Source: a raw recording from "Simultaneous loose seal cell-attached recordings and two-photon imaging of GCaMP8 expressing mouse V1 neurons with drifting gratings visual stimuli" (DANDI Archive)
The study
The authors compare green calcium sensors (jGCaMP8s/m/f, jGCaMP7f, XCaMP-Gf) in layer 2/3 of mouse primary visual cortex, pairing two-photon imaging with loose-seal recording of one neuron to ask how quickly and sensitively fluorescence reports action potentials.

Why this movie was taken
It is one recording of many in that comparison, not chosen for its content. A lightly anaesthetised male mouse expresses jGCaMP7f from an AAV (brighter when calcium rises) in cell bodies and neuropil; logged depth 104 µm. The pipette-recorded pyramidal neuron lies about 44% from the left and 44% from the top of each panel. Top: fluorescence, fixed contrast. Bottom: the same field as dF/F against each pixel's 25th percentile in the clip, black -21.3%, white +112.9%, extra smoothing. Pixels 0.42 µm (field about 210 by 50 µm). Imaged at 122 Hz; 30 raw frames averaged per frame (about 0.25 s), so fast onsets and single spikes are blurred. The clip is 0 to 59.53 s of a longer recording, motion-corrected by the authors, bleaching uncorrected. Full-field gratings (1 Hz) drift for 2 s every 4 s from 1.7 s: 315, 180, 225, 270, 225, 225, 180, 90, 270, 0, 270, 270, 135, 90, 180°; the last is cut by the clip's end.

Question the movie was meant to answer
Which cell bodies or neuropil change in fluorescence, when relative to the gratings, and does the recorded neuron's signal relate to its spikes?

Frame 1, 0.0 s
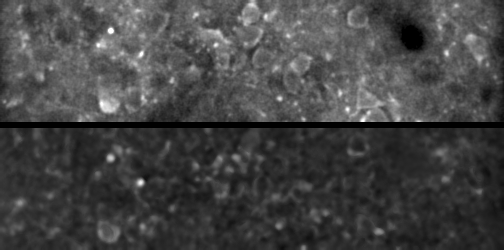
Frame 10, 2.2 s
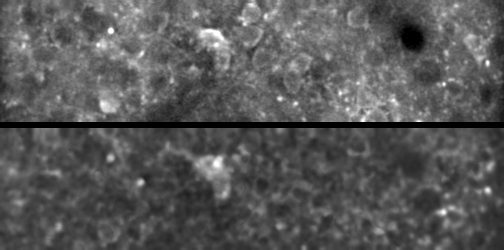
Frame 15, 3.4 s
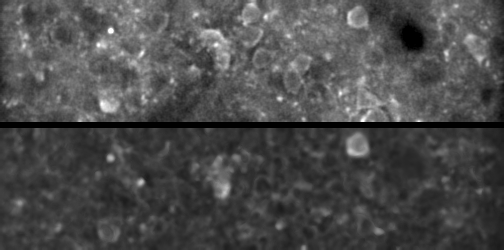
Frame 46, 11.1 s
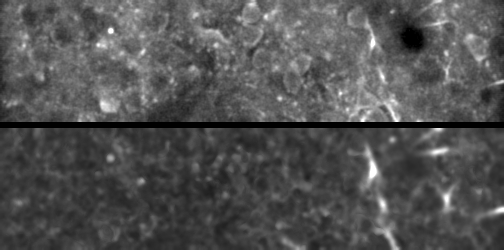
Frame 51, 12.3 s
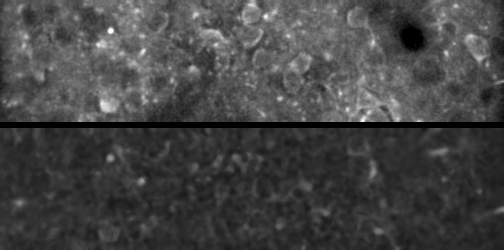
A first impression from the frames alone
A bright punctum travels several micrometres through otherwise registered tissue. Seen: the strongest isolated punctum changes position through the minute, moving right and slightly upward. Reading the contact sheets gives a total of roughly 4-5 µm, about half of it before 24 s while the plane was steady, and it slows later. Another bright punctum about 15 µm away and the nearby curved process keep their places, so this is not residual whole-field motion. The tissue went to one side in depth, back, and then to the other side, yet the shift keeps one direction, which argues against a slanted neurite sliding through the plane. A dark notch ahead of the punctum early and behind it late, and its striped look around 16-24 s, fit a moving object measured against a per-pixel baseline. The notes treated it as a static structure or an active bouton; its dF/F may be mostly motion. Inference: a transported or autofluorescent organelle, cargo in a motile microglial or other glial process, or debris dragged by slow local flow or strain around the pipette. Its path has a component toward the recorded cell, but one object cannot show attraction.

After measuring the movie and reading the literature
A bright speck creeps through still brain tissue
In one minute of imaging in a mouse's visual cortex, one bright speck about 2-3 micrometres across slid about 4.4 micrometres in one direction, slowing and becoming rounder and brighter, while the specks measured around it stayed within about a quarter of a micrometre of their places; what the speck is remains unknown.

First, what is missing or failed. One colour and one plane cannot identify the object. My claim that it follows a visible fibre failed: the faint ridge on its path is no stronger than many random paths. This is one spot, in one of six movies.

What is seen is clear. About 34 µm left of the recorded neuron, a bright spindle slides right and upward through the minute, 4.4 µm net, slowing from 0.12 to 0.045 µm/s. I tracked it in the fluorescence panel, so this is not a baseline effect of the dF/F panel.

The surroundings hold still: five of five puncta 5-18 µm away stay within about 0.25 µm, and local patches mostly shift by a fraction of a pixel. One patch beside the pipette shifted about 1 px late. The hard rival is a slanted neurite cut at changing depths, since this plane wanders. Among 181 pairs of early and late frames whose surroundings match as well as early frames match each other, the spot is displaced in all 181, median 2.7 µm. These rest on five late frames; the last 13 s match early frames less well. A single peak glides, so blinking sites are excluded.

The spot also becomes rounder, and at matched depth its integrated signal is 1.6-1.8 times early while a static spot holds at 0.95-1.04. The rise is not monotonic: signal first dipped.

Could processing have made this? Averaging 30 frames blurs motion within a quarter second, about 0.03 µm here, and cannot create a minute-long drift. Rigid or local registration would move neighbours too. Clipping affects late brightness but not frame 188, which still shows 1.61 times. The clip is an excerpt, so start and end are unseen.

Identity is inference. Rounding and brightening favour, modestly, a sensor-filled swelling moving in a neurite (about 38%) over an autofluorescent or degradative body in neurite or glia (about 32%). It is far slower than tagged axonal vesicles (PMC9718525), similar late to microglial fronts and faster early, and faster than retracting cut axoplasm. Neither gratings nor the recorded cell's direction explains it.

It did not recur in five movies from other mice. The detector recovered 29 of 30 bright synthetic movers but 16 of 30 at half that brightness, and 20 of 21 candidate tracks were not moving spots by eye. The source-paper passages I read do not discuss moving puncta. Organelle and glial motion in vivo is well known, so this is a clean, single, unidentified new case.

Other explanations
1. Degradative or autofluorescent body in a neurite or a glial/microglial process, about 32%. For: compact, bright, no grating response; 2.7-7 µm/min is similar late to, and faster early than, microglial damage-directed fronts of 1.2-2.6 µm/min (PMC6513965); lipofuscin-like autofluorescence occurs in young microglia (PMC10624656). Against: change of shape and signal. Axonal LAMP1 and NPY carriers are far faster, 1.1-2.4 µm/s (PMC9718525).
2. Retraction bulb of a neurite cut by durotomy or pipette, about 13%. For: rounding, signal gain, slowing. Against: severed cortical axoplasm retracts about 11 µm per 60 min (PMC7677840), some 15-40 times slower, though that is an hour's average. My earlier counter-argument, a thread left behind, is withdrawn.
3. Debris or local flow near the pipette, about 9%. Against: five neighbours fixed to about 0.25 µm.
4. Slanted or curved neurite cut by slow depth drift, about 8%. For: drift exists over 0-24 s (PC1 -22 to -8); an oblique-to-steep neurite would look long then round and slow. Against: 181 of 181 depth-matched pairs are displaced.
5. Brightness exchange or registration error: essentially excluded.

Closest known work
Nearest: PMC9718525 (opened, passages): tagged organelles moving in mouse cortical axons in vivo under two-photon. Same: tissue, method, directed motion. Differs: known tags, 1.1-2.4 µm/s. Left as new: one slow, large, unlabelled body that rounds and brightens while moving, in a calcium-sensor movie.
PMC6513965 (opened, passages): microglial process fronts, 1.2-2.6 µm/min; labelled microglia, laser damage.
PMC7677840 (opened, passages): cut cortical axons, axoplasm retracting about 11 µm/h; known lesion, far slower.
PMC10624656 (opened, passages): lipofuscin-like autofluorescence in young microglia; no motion in what I read.
PMC9406316 (opened, passages): mechanically induced axonal varicosities; no travelling swelling in what I read.
PMC8423438 (opened, passages): dendritic mitochondrial motility with GCaMP6 in V1; young mice, other label.
PMC4424843 (abstract only): microglial calcium after injury; ubiquitous label, unlike here.

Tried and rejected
Registration error. Depth-driven sliding (181 matched pairs). Two-site exchange. dF/F artefact: tracking used fluorescence only. Grating drive of speed or brightness. Attraction to the recorded neuron: heading 50° off. My own claim that the spot runs along a visible fine process: failed against random paths, withdrawn. My earlier statement that the largest other tracks had been viewed was wrong: some were not; all 21 now have been. The 'left' control punctum sat on a fit bound, not used.

